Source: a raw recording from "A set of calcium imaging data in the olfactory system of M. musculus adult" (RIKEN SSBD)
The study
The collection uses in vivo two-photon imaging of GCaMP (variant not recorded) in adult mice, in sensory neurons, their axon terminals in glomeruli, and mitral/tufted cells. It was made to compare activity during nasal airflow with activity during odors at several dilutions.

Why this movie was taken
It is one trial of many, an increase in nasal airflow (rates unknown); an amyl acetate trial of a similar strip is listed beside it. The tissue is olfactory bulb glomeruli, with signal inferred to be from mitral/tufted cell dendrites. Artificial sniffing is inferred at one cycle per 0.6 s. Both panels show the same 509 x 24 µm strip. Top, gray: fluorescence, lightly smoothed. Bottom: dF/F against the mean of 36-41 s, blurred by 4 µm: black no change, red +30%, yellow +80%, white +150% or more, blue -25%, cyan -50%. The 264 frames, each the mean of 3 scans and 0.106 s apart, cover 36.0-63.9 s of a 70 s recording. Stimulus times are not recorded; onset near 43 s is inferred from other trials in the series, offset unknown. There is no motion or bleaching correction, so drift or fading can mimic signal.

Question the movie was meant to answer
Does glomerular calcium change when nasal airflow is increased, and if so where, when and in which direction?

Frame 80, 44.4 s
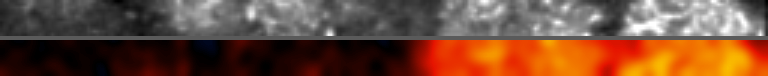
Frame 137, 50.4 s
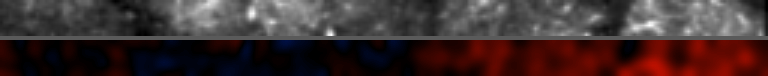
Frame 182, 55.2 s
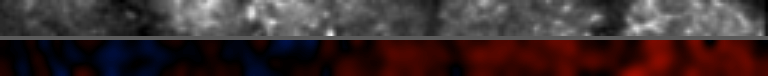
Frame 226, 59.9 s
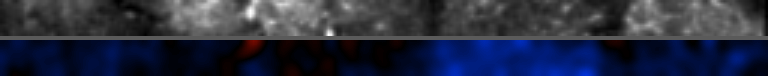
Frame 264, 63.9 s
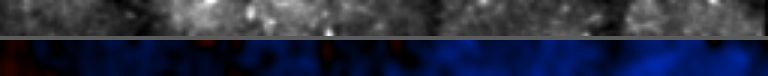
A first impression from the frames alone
Abrupt step below resting calcium after about 12 s of raised activity, with the sniff rhythm kept at reduced size. Seen: after a last full volley near 55 s, calcium crosses baseline within about 0.3 s to roughly 11% below. It reaches 13-17% below near 57-58 s and stays about 12% below to the end, still pulsing at about half its resting size. The kymograph shows the change as one sharp edge, and it stops at the border with the adjoining neuropil. Inference: airflow probably fell back, leaving adapted terminals, presynaptic GABA-B inhibition or feedback inhibition to hold release below rest. A large loss of tonic level with a partly preserved rhythm suggests that resting calcium contains a tonic, airflow-dependent part. Fading and depth shift may deepen it.

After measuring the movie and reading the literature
Excited glomeruli dip below rest after stimulus ends
In two trials of one strip of a mouse's smell map, all four cases of a region held active for about 12 seconds, by stronger airflow or by an odor, ended with calcium below its resting level and weaker pulses at each sniff, so the dip is not special to airflow, though its cause was not tested.

Mitral and tufted cell dendrites in a glomerulus gather input from sensory neurons carrying one receptor type. Here the nose was apparently ventilated at one sniff per 0.6 s, and airflow was raised from about 43.3 s. The first reader saw the dimmer responding glomerulus fall abruptly below rest after about 12 s, still pulsing at reduced size.

What cannot be tested comes first: there is no stimulus log, only one trial of each kind, and no way to see the cause or the site.

The drop is real. Its two-cycle mean changes by -0.318 at 55.8 s, against -0.118 to +0.057 within the resting period. It stays about 25% below rest in the gray panel, or 12% in the offset-laden colours, to the end. Sniff amplitude falls to 45% of rest at an unchanged period. It is not confined to this glomerulus: the bright one steps down as well.

The amyl acetate trial of the same strip is the most telling comparison. Over both trials, 4 of 4 region-trials with sustained excitation end below rest. Of 8 without it, 7 show no clear fall; the exception is left tissue in the airflow trial, which sinks to -0.087 without a sharp step. The dim glomerulus, suppressed by odor, rises at the same moment (+0.156). So the undershoot goes with having been excited, by airflow or odor. It is not a graded rule: dim and bright were excited alike by airflow but fell by 25% and 16%, and within responding tissue excitation and fall hardly correlate (-0.14).

The reader's separate tonic component is not required but not excluded. Mean and sniff amplitude share a line per region, which predicts the post-step mean in 5 of 6 region-trials (dim -0.242 predicted, -0.248 seen). It fails for left tissue with airflow, and the airflow trial's earlier periods alone predict too deep a fall for dim (-0.377) and too shallow for bright. The early response also lies above the line.

Averaging and display cannot make a step lasting 8 s. Slow fading and a sinking baseline may deepen it by a few percent.

Sensory neuron adaptation is the likeliest cause by inference: the nearest paper opened, PMC4585128, shows prolonged odor lowering later glomerular responses while nerve stimulation still works. What is left as new is the sub-rest level and weak clean-air sniff response, after airflow as well as odor. The probable source paper could not be opened and may plot these traces. This is a new case of a known kind.

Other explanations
1. Reader's separate tonic, airflow-dependent calcium lost while the rhythm is spared. For: the mean falls below the old troughs; the early response has an extra slow part above the line; the same-trial line misses. Against: the rhythm is not spared but falls to 45%, and the two-trial line needs no separate part. About 20%.
2. Airflow lower after the step than before it. For: no flow log; left tissue sniff amplitude falls slightly (0.048 to 0.037) and its mean falls without having been excited. Against: neuropil rhythm unchanged (0.083, 0.080), G2 slightly larger, and undershoot in other regions in the odor trial. About 10%.
3. Bleaching, focal shift or the sinking baseline. For: slow declines in left tissue, the dark gap and the dim baseline; may add a few percent. Against: the 0.3 s edge, no step in G2, G3 or neuropil, and a rise of the dim glomerulus in the odor trial. As main cause, under 3%.
4. Lateral inhibition from other glomeruli. For: the dim glomerulus is suppressed while neighbours respond to odor. Against: after offset the responding neighbours are themselves below rest. About 8%.
5. Within the main explanation, presynaptic GABA-B or feedback inhibition in place of sensory adaptation: not testable here, about 30% as main cause.

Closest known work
Nearest opened: PMC4585128. Mouse M/T GCaMP2; a 30-s odor lowers later glomerular odor responses for minutes (70% at 1 min), attributed to peripheral adaptation because nerve stimulation still works. Same: reduced response after prolonged excitation. Left as new: resting level and clean-air sniff response below baseline, after airflow as well as odor; passages read show no undershoot.
PMC3027679 (opened): rat M/T units; deodorized nasal flow drives spontaneous firing, and lower flow gives less firing (41 to 24 Hz). Same: resting activity depends on airflow. Differs: no step-off undershoot in the passages read.
PMC13116878 (opened): basal glomerular calcium in awake mice falls when a nostril is plugged. Same: part of resting calcium is airflow-driven. Differs: minutes-scale plugging.
PMC8059884 (opened): glutamate below baseline accompanies M/T suppression, with sensory adaptation listed as a possible cause. Differs: odor presentation.
PMC7378796 (opened): sniff-locked GCaMP in the bulb; cites Iwata 2017.
PMC3610170 (opened): odor-evoked M/T calcium modelled as summed sniff responses with habituating amplitude. Differs: not applied to post-stimulus undershoot.
PMC6597857 (opened): inhalation-linked suppression in M/T cells, including to clean air, but sparse. Differs: suppression within a sniff.

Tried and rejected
Drift, focus change, duplicate frames and saturation: rejected as main cause. Three-scan averaging (0.106 s), blur, gamma and display colours cannot create a lasting step, but they set its apparent depth (12% or 25%) and shave sniff peaks. The excerpt starts at 36 s, so an unusual baseline before it cannot be excluded, and recovery after 63.9 s is unseen. A graded dose rule within responding tissue: tested and not found. Indicator decay fits gave 0.31-0.57 s in odor traces but 0.72 and 1.20 s with large errors with airflow, so they do not decide between summation and a tonic part. Sniff-phase shifts: rejected, since fitted phase drifted in non-responding tissue too. The step noise estimate of a check overlapped the onset response and is replaced by a check.

